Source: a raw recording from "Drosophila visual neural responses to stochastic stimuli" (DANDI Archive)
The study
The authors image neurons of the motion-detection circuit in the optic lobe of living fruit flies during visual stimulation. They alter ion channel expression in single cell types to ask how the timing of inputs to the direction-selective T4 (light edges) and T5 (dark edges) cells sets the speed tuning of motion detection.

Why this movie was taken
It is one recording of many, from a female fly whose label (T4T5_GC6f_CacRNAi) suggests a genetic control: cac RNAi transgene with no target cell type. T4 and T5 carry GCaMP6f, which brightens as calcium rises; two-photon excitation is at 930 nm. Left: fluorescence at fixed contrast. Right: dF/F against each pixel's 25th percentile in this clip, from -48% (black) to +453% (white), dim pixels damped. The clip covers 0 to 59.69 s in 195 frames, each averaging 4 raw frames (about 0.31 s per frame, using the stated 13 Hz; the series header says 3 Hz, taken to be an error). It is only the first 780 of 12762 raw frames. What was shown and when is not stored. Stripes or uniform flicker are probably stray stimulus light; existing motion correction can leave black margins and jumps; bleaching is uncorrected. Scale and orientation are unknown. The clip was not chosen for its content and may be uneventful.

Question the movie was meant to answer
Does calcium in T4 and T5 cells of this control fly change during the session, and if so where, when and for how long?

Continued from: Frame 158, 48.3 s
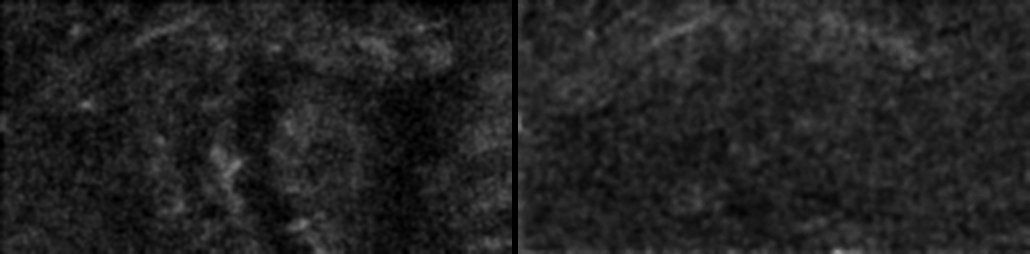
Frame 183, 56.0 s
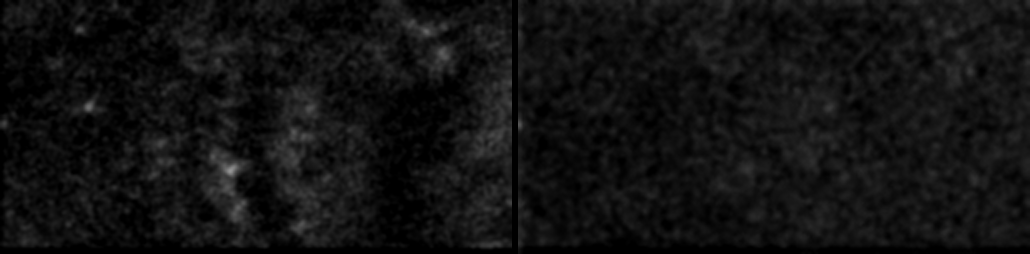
The T4/T5 population has settled close to resting calcium, but a short, strong local event followed the fourth burst. At 48.9 to 49.2 s a compact spot across the gap near the field edge rose to about 250% above its surroundings, at the site where that burst had begun, and it was largely gone by 49.8 s. Weaker rises accompanied it in the band and around the gap's far end. These few columns were therefore probably driven twice, about 3 s apart, while the far end was only weakly active. Activity at both ends in the same frame fits one sweeping edge poorly. It could reflect a second, local input or spontaneous firing.

The diffuse stray light fell between 48 and 52 s, as it had around the second burst, so dark edges may again be involved, which would favour T5.

I described the straight fibre bundle as almost gone at 48.3 s, but it was clear again at 49.5 s, still traceable at 51.1 s and lost by 52.3 s. It outlasted the swept sites by over two seconds, so its visibility may depend partly on focus as well as calcium.

A small arc in the band rose weakly at 51.4 to 52.0 s and a diffuse patch across the gap at 52.6 to 53.2 s. From 53.5 s dF/F is nearly flat, while the original clump and isolated punctum remain visible, consistent with resting indicator signal.

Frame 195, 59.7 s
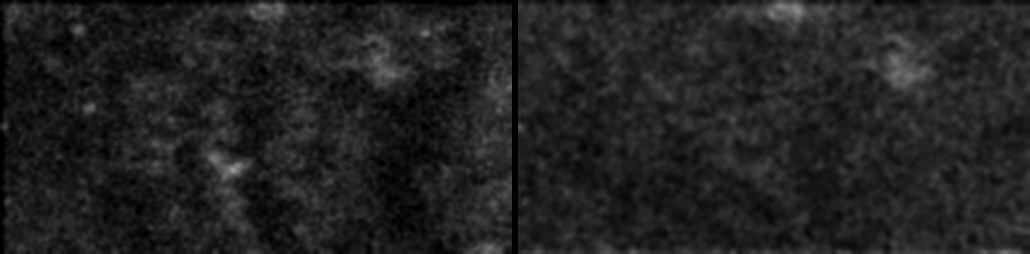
A fifth, weaker episode of T4/T5 activity is under way as the clip ends. A ring of processes at the end of the band showed briefly at 56.3 s, and a diffuse patch across the gap rose at 56.6 s. By 57.8 s that patch was fading as the ring and straight fibres on the side away from the gap brightened. At 58.5 s calcium rose in a lobed patch farther across the gap, where the 20 s cluster had been, and weakly along a strand leading to the original clump. The clump was raised at 59.1 and 59.4 s and close to rest by 59.7 s. The lobed patch and a spot at the field edge remain raised, perhaps from continued input. The scattered order fits one moving edge poorly.

The whole dF/F background also climbs from about 57 s, in unlabelled tissue too, so stray stimulus light is probably rising as it did around the first and third bursts.

Calcium in these cells therefore does change, in local episodes with strong phases starting near 11.4, 23.4, 33.2 and 45.5 s, smaller events near 20, 43 and 49 s, and this last one. Most sites are active for under 2 s. The bursts accompany alternating rises and falls of stray light, and other control flies share their timing, so visual responses are more likely than spontaneous activity for the bursts, though not established for the small events.

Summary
T4 and T5 cells compare signals from neighbouring points in visual space. In other work, T4 responds to moving light edges and T5 to moving dark edges (PMC7069908). Preferred motion depolarises them, voltage-gated channels admit calcium, and pumps and buffers clear it. GCaMP6f reports the balance. This control fly probably keeps normal cacophony channels.

The population began near resting calcium, with small rises near 2.5 s and 8.3 to 9.8 s. Four strong bursts followed, at about 11.4 to 14 s, 23.4 to 28 s, 33.2 to 36 s (after a weak start at 31.4 s) and 45.5 to 48.3 s. In the first two, activity travelled along the tissue in one direction. In the third and fourth it travelled back, along the band and, apart from a brief opposite shift at 34.5 s, across the dark gap. Short local events came near 20, 43 and 49 s, and a weaker, scattered episode from about 56.5 s had not ended at 59.7 s.

A diffuse background, present in unlabelled tissue too, rose during 8.6 to 13 s, fell from 20.6 s, rose from 33.2 s, fell from 48 s and rose again from 57 s. It is probably stray stimulus light. Five other control flies share similar light changes and are active at nearly the same times. The bursts are therefore probably visual responses: light edges around the first and third, dark edges around the second and fourth, with the motion reversed between pairs. The edges themselves are a guess, because the stimulus is not recorded.

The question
Yes, within this first minute. Calcium changes in local episodes in which raw GCaMP6f and dF/F rise well above the background, for example at 12.3, 24.3, 34.2 and 47.4 s, whereas local dF/F is almost flat at 0.0, 22.2, 31.1 and 56.0 s. The sites are processes in the bands beside and including the original clump, their fine neurites and fibres, and the neuropil across the dark gap. Bursts lasted about 3 to 5 s. Single sites typically lasted about 0.6 s at half height, and almost all under 2 s.

Resting structure stayed in place and nearly unchanged in pattern, so movement explains little of the strong activity. Slow focus drift or small focus shifts may contribute to faint processes. The slow whole-field rise should not be read as calcium. The layers cannot be named, nor T4 separated from T5, and this opening minute cannot represent the whole session.

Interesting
First, the direction of recruitment reversed between the first and second pairs of bursts, while the light alternately rose and fell. Light and dark edges moving one way and then back would do this. I am fairly sure of the reversal, which three other control flies also show, and moderately sure of the cause. Aligning the recordings to the stimulus log, and imaging T4 and T5 with separate drivers, would test it.

Second, activity advanced the same way on both sides of the dark gap, most clearly between 45.5 and 47.7 s. Two neuropil layers may share a retinotopic map and input. I am fairly sure of the parallel shift, despite the brief divergence at 34.5 s. Mapping receptive fields on both sides with small flashes would test it.

Third, some sites kept their calcium longer than the sweep. A star-shaped patch across the gap stayed raised from 25.5 s to about 28 s, and straight fibres remained traceable at 51.1 s, about 3 s after the sweep passed. Continued input or slow clearance in thick neurites could explain this. My confidence is low for the fibres, because focus may contribute; volumetric imaging with a structural marker, then cacophony knockdown in T4/T5, would help.

